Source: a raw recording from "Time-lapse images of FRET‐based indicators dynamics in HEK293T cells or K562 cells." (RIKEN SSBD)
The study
Clustered protocadherins are cell-surface adhesion proteins involved in neuronal self-recognition. Fluorescent donor and acceptor versions are tested for FRET between neighbouring cells. The collection compares original with optimized linkers, and matched with mismatched protocadherin pairs.

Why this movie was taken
It is one of several recordings of the matched γB2-γB2 pair with optimized linkers. Live human HEK293T cells from two separately transfected populations were mixed and imaged 24 h later on an Olympus FV1000 confocal (60x, one plane). One population carries mouse γB2 with mTurquoise2 in EC1 (donor; top panel, cyan, 405 nm excitation), the other γB2 with Venus in EC5 (acceptor; bottom panel, yellow, excited directly at 515 nm, so not a FRET channel). Both lack the intracellular domain. Both panels show the same 27.6 x 7.2 µm field, 0.046 µm per pixel. 60 frames, about 1.03 s apart, 0 to 60.9 s. Between frames 10 (9.2 s) and 11 (10.3 s), a 515 nm pulse was aimed at an undrawn 2.8 µm circle, about 20% from the left and 62% from the top of each panel, to bleach Venus. Lightly smoothed; contrast fixed separately per channel; no drift or fading correction; brightest donor pixels saturate. Imaging temperature unknown.

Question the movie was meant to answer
Does donor or acceptor signal change after the pulse, where, and how does it behave afterwards, compared with the rest of the contact?

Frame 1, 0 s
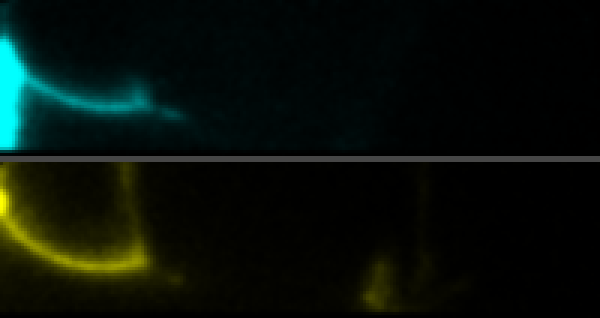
Two HEK293T cells appear to be held together by γB2 protocadherins reaching across the gap between them. In other structural work, the EC1-4 domains of matched clustered protocadherins pair antiparallel with those of the partner cell, while EC5-6 pair within the same membrane, building a zipper-like lattice (PMC8901172). That arrangement should bring mTurquoise2 in EC1 near Venus in the partner's EC5, so the excited donor can pass energy to Venus and emit less light itself. Without intracellular domains, adhesion rests mainly on these outer domains.

The pulse is aimed at the outer half of the bright, curved part of the contact. If FRET is occurring, donor there should brighten; Venus recovery will then report how freely acceptor molecules exchange.

Now, before the pulse, both proteins line the same curved junction. Beyond its corner a thinner, dimmer stretch carries both and ends in a small Venus spot, so it is probably an outer tip of the contact. Venus also continues, more faintly, up the free side of one cell, where donor is nearly absent, identifying that cell as the acceptor cell; the donor cell probably lies on the other side of the curve. Stronger Venus at the junction fits trapping by trans binding, though membrane tilt or overlap could contribute. The saturated donor mass at the inner end may be a larger contact or an internal store. Colocalization alone does not establish FRET.

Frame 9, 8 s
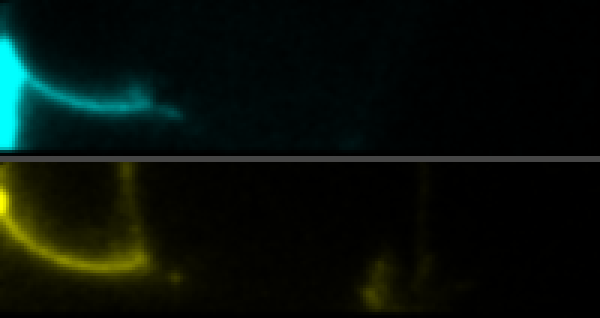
The junction holds steady through the pre-pulse baseline. γB2 keeps both cells' membranes apposed along the same curve, and neither protein visibly redistributes along it. Without intracellular domains, this fits a contact maintained by extracellular binding, although eight seconds is too short to show how stable it is. Steady brightness also cannot reveal whether individual molecules are exchanging, because balanced arrival and departure would look the same.

Venus along the whole bright junction fades by roughly 15%, most likely from repeated 515 nm excitation. If those acceptors were taking energy, mTurquoise2 should rise by a few percent; it drifts up by about that much, but the change is too close to frame-to-frame noise to count as evidence of FRET. At the corner of the contact the small donor-bearing protrusion changes shape slightly, probably through membrane ruffling or movement through the focal plane. That protrusion lies in or near the bleach target, so its donor changes after the pulse will need caution.

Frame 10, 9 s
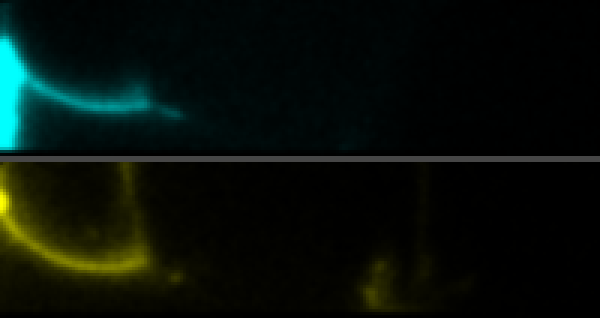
The two cells hold the same γB2 contact in this last view before the pulse, with mTurquoise2 and Venus still lining the same curve and no clear gain or loss of either along it. This frame is therefore the reference for the bleach. By the stated position and size, the circle should cover roughly the outer half of the bright curve, including the corner with its donor-bearing protrusion, and stop about a micrometre short of the Venus spot at the thin outer tip. The inner stretch, toward the saturated donor mass, and that tip should therefore both keep their Venus; the inner stretch is the better comparison because the tip is dim.

At the corner, the protrusion again changes outline slightly within a second, most likely from small membrane movements. A dequenching signal should instead be a rise along the bleached junction itself, coinciding with Venus loss. Faint Venus specks inside the acceptor cell differ between frames; they could be trafficking vesicles, but are too close to noise to follow.

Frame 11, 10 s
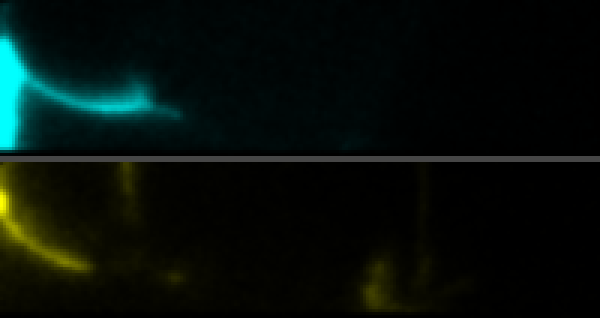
The γB2 proteins reveal that they were transferring energy across the contact. The pulse destroys about 90% of the Venus along the outer half of the bright curve, and within the same one-second interval mTurquoise2 brightens by about 50% along that stretch. The protrusion at the corner brightens as well, so its donors probably faced Venus too. The inner stretch loses only several percent of its Venus and its donor changes little. With their acceptors gone, the excited donors emit light they had been passing on. Because donor and acceptor were made in separate cell populations, this most likely reports trans pairing between the two cells.

Arrival of new donor protein or membrane movement is unlikely to cause a rise this fast that matches the bleached zone without changing the contact's shape. Bleached Venus turning into a donor-like fluorophore is another possibility, but the acceptor cell's bleached side membrane gains far less donor-channel signal for the Venus it loses than the contact does, which argues against it. Cyan proteins can also brighten by 10-15% after yellow excitation alone (PMC3072413), too little to explain this rise by itself.

The Venus spot at the contact's outer tip survives, slightly dimmed, so it lay outside the target. The sharp Venus boundary shows little lateral mixing so far.

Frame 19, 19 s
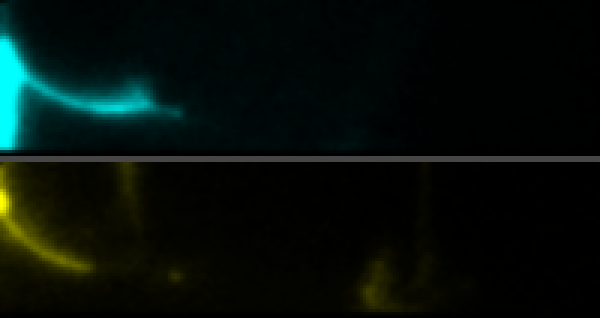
The γB2 contact behaves as a nearly locked assembly of acceptors. Nine seconds after the pulse, Venus has not visibly refilled the bleached stretch, and its boundary with the inner stretch stays in place, softened only slightly. mTurquoise2 along the bleached stretch has not dimmed at all; it is a little brighter than just after the pulse, about 55-60% above baseline, as expected if its donors still face dark acceptors. A brief laser disturbance would more likely have faded by now.

The inner stretch is also changing slowly. Its Venus continues to fade under imaging, while its mTurquoise2 has crept up by just under a tenth. Gradual loss of working acceptors would free some donor emission there, although small movement of the contact could contribute.

On the acceptor cell's side membrane the Venus streak thins into the bleached zone without measurably advancing. Free membrane is therefore not visibly refilling faster than the junction, and slow exchange cannot yet be assigned to trans binding alone; lattice packing or general trapping of the protein could contribute. Because these proteins lack intracellular domains, cytoplasmic anchoring through that region cannot explain the retention.

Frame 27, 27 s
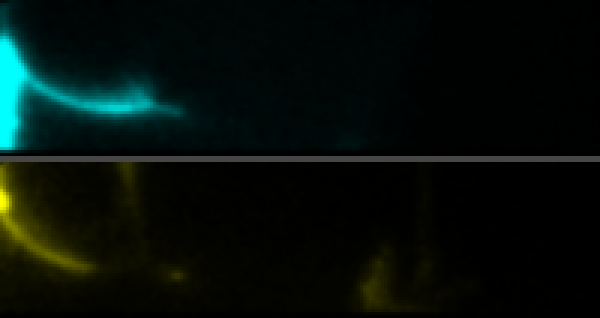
The γB2 lattice still holds its acceptors in place about 17 seconds after the pulse. Venus shows no clear refilling of the bleached stretch, and its boundary with the inner stretch remains in the same position. Membrane proteins diffusing freely at typical rates, roughly 0.1 µm²/s or more, would have spread over a micrometre or two by now, so exchange within the contact must be far slower.

mTurquoise2 stays about 50% above baseline along the bleached stretch but has begun to fall from its peak, while along the inner stretch it keeps rising, now by about a tenth. The two stretches are thus starting to converge. Since no Venus returns, restored FRET is an unlikely cause of the fall; donors without acceptors stay excited longer and can bleach faster (FRET protects donors in other work, PMC6023872), and slight movement could add. The inner rise fits continued loss of Venus to imaging.

On the acceptor cell's side membrane, the Venus streak keeps a faint lower tail that makes no further advance beyond frame-to-frame flicker. Faster exchange in free membrane is not visible, though continued imaging loss may hide it.

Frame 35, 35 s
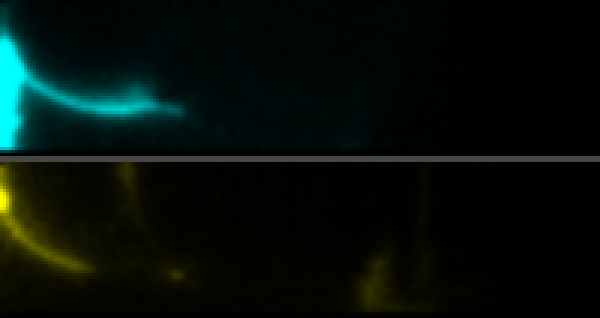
The γB2 contact remains locked about 25 seconds after the pulse. Venus still ends at the same place along the junction and does not visibly refill the bleached stretch, so intact acceptors have spread no more than a few tenths of a micrometre. That implies effective diffusion probably below 0.01 µm²/s, as expected if molecules must release both their trans partners and their lattice neighbours before moving. mTurquoise2 stays about 45% above baseline along the bleached stretch; its slow dimming, without returning Venus, fits donor bleaching or slight movement better than restored FRET.

The contact's outer tip is changing. It swings gradually toward the acceptor cell, and its mTurquoise2 is now nearly half again as bright as before the pulse, while its Venus holds its level although Venus elsewhere fades. More of both proteins may be gathering there as the contact grows, or the membrane may be moving into focus; this is not dequenching by the pulse, which largely spared the tip.

On the acceptor cell's side membrane, the thin Venus tail flickers without extending, so refilling of free membrane is not shown.

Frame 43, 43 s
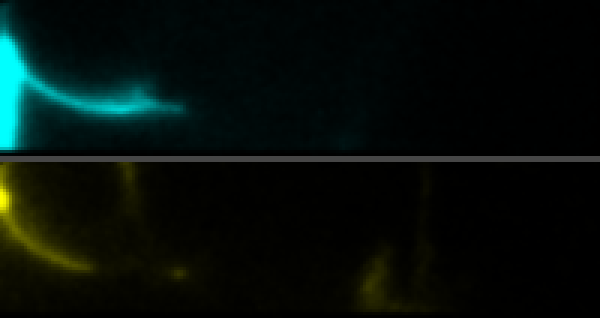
The γB2 contact stays largely locked about 33 seconds after the pulse. Intact Venus flanks the bleached stretch on both sides, in the inner junction and in the small spot at the outer tip, yet neither source visibly spreads into the gap. The inner boundary has not shifted and has softened by only one or two tenths of a micrometre since the pulse. Imaging loss, which has now taken more than a third of the inner Venus, could mask a small overall recovery, but it should not keep that edge narrow if acceptors were mixing, so slow exchange remains the better explanation.

mTurquoise2 along the bleached stretch has eased to about 40% above baseline, still consistent with donors lacking working acceptors, while the inner stretch has risen by about 15% as its own Venus fades. The outer tip has now swung about 0.2 µm toward the acceptor cell in both proteins, so the two membranes move together there, and its mTurquoise2 stays about half again as bright as at the start.

The lower Venus tail on the acceptor cell's side membrane fades in and out without advancing, so faster diffusion in free membrane remains unproven.

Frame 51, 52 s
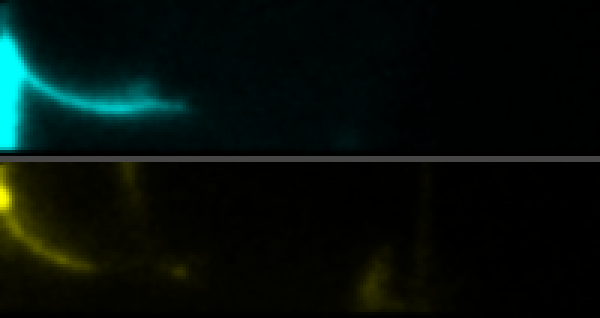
The γB2 contact stays locked about 42 seconds after the pulse. The inner Venus boundary is still in place, and the bleached stretch does not measurably refill. Free diffusion at even 0.01 µm²/s would by now have blurred that edge over nearly a micrometre; its actual broadening corresponds to only about 0.001-0.002 µm²/s, or to a small mobile fraction. The outer tip shows a faint Venus haze on its inner side, but this is near the noise and is not yet evidence of exchange.

mTurquoise2 remains nearly 40% above baseline along the bleached stretch, so FRET has not visibly been restored there. Only Venus γB2 was marked by the bleach: donors could swap along the contact and still brighten wherever they faced dark acceptors. Donor immobility is therefore inferred from pairing, not measured.

The outer tip keeps swinging toward the acceptor cell, now by about 0.3 µm, and its mTurquoise2 is roughly 60% above its starting level. Continued membrane movement or contact growth there contrasts with the fixed junction beside it. The acceptor cell's side-membrane tail only flickers.

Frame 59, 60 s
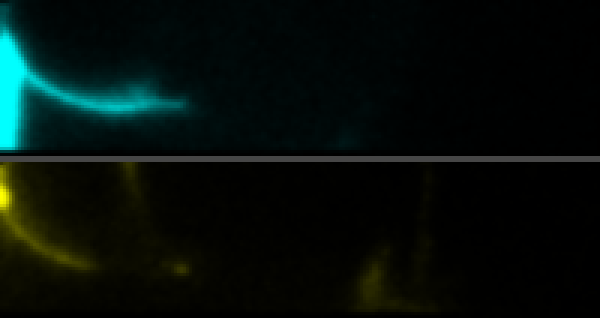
The γB2 contact nears the end of the recording still locked, about 50 seconds after the pulse. Intact Venus stops at the same boundary, and the faint haze beside the outer tip has not grown into the gap, so it gives no evidence of exchange. mTurquoise2 along the bleached stretch is still about 37% above baseline but has lost roughly a third of its rise since the peak, a decline local to that stretch. No Venus returns with it, so donor bleaching or small movement is more likely than restored FRET. Over the same period inner Venus has faded to about half and inner mTurquoise2 has risen about 20%, probably in part because imaging removes acceptors there too.

Overall, the donor rose abruptly where Venus was destroyed and has only partly relapsed, which best fits trans FRET between matched γB2 on the two cells. Acceptor molecules in the junction exchange little within a minute, consistent with trans pairing and lattice packing. This contact alone cannot separate those two causes or show that matching is required; mismatched pairs would test the latter.

The acceptor cell's side membrane does not measurably refill either, so the movie does not show that retention is special to the junction.

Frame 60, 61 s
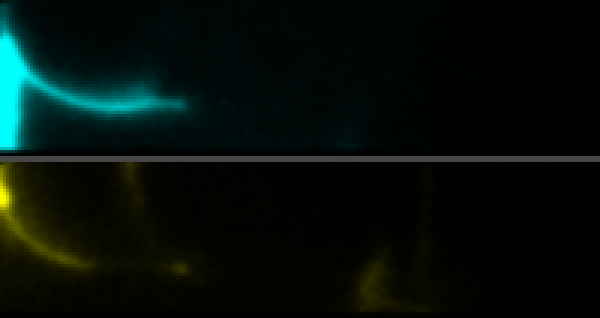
The γB2 contact does not visibly change in this last second. mTurquoise2 stays bright along the bleached stretch, and Venus keeps its inner boundary. A trace of Venus within the gap is no stronger than frame-to-frame flicker, so it is not evidence of recovery. The acceptors in the contact therefore remain largely unexchanged about 51 seconds after the pulse, and the donors there still lack working partners.

The outer tip, where mTurquoise2 and the surviving Venus spot run together, is probably a further stretch of contact with intact acceptors. The bleached segment is thus flanked by junction on both sides, with neither side visibly supplying Venus, which strengthens the case for slow acceptor exchange. Compared with the start, the tip lies nearly 0.4 µm closer to the acceptor cell and the donor-bearing protrusion at the corner is broader and more diffuse, probably through slow membrane movement, while the junction beneath keeps its curve.

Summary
ΓB2 protocadherins join two HEK293T cells by pairing across the gap between their membranes. In matched pairs, mTurquoise2 on one cell probably lies close enough to Venus on the other to pass it energy. From 0 to 9.2 s, both proteins line a stable curved contact, with Venus fading by roughly 15% from imaging. By 10.3 s, the pulse has removed about 90% of the Venus from about 3 µm of contact, and mTurquoise2 there has brightened by about 50%, as expected when donors lose their acceptors. The rise peaks near 55-60% and eases to about 37% by 60.9 s. Venus does not visibly refill the gap; its inner boundary stays in place and broadens only from about 0.36 to 0.53 µm, equivalent to roughly 0.001-0.002 µm²/s. The acceptors therefore exchange slowly, consistent with trans pairing and lattice packing, although general trapping is not excluded. Lacking the intracellular domain, they cannot be anchored through it. Meanwhile, inner Venus fades to about half and inner mTurquoise2 rises about 20%, and the corner protrusion and outer tip move. Donor mobility and absolute FRET efficiency remain unmeasured.

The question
Yes: Venus falls and mTurquoise2 rises together in the target, between the frames at 9.2 and 10.3 s. At that moment the inner contact keeps most of its Venus and its donor changes by only about 5%. Frames at 27, 52 and 61 s show that the donor rise persists, though it declines by about a third, and Venus does not visibly recover. The inner donor climbs gradually instead, probably in part because imaging bleaches its acceptors. The movie clearly answers whether, where and how the signals change. It supports trans FRET strongly but only partly proves it, because it contains no mismatched pair, donor-only bleach or spectral control for Venus photoconversion or donor photoactivation. The acceptor cell's bleached side membrane gained little donor-channel signal, which argues against photoconversion. Fading, the moving protrusion and donor saturation beside the contact limit measurement of the rise and its later decline.

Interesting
1. The outer tip keeps its Venus and swings about 0.4 µm toward the acceptor cell between 0 and 61 s, with mTurquoise2 moving alongside. The two membranes may be mechanically coupled there. The movement is clear; coupling is moderately likely. Bleaching the tip would test for FRET, and calcium chelation would test whether adhesion keeps the proteins together.

2. mTurquoise2 at this tip gains roughly two-thirds by the end, while its Venus holds near its starting level although the inner contact's Venus halves. Both γB2 proteins may be joining a growing contact, or the membrane may be coming into focus. Confidence in growth is low. Z-stacks with a separate membrane dye would distinguish these, and this tip should not be counted as dequenching.

3. Donor brightness in the bleached and inner stretches converges: one falls from its peak while the other climbs. Donors freed from FRET may bleach faster while imaging slowly unquenches the rest, or the contact may be moving slightly. The convergence is clear; its cause is not. Repeating the recording at lower 515 nm and 405 nm power, and without the pulse, would separate these.

4. Venus on the acceptor cell's side membrane keeps a faint tail in the bleached region but does not measurably advance, so free membrane is not shown to refill faster than the contact. Confidence is limited because the tail is dim. Matched bleaches of free membrane and contact, plus trans- and cis-interface mutants, would test whether slow exchange is specific to the junction.

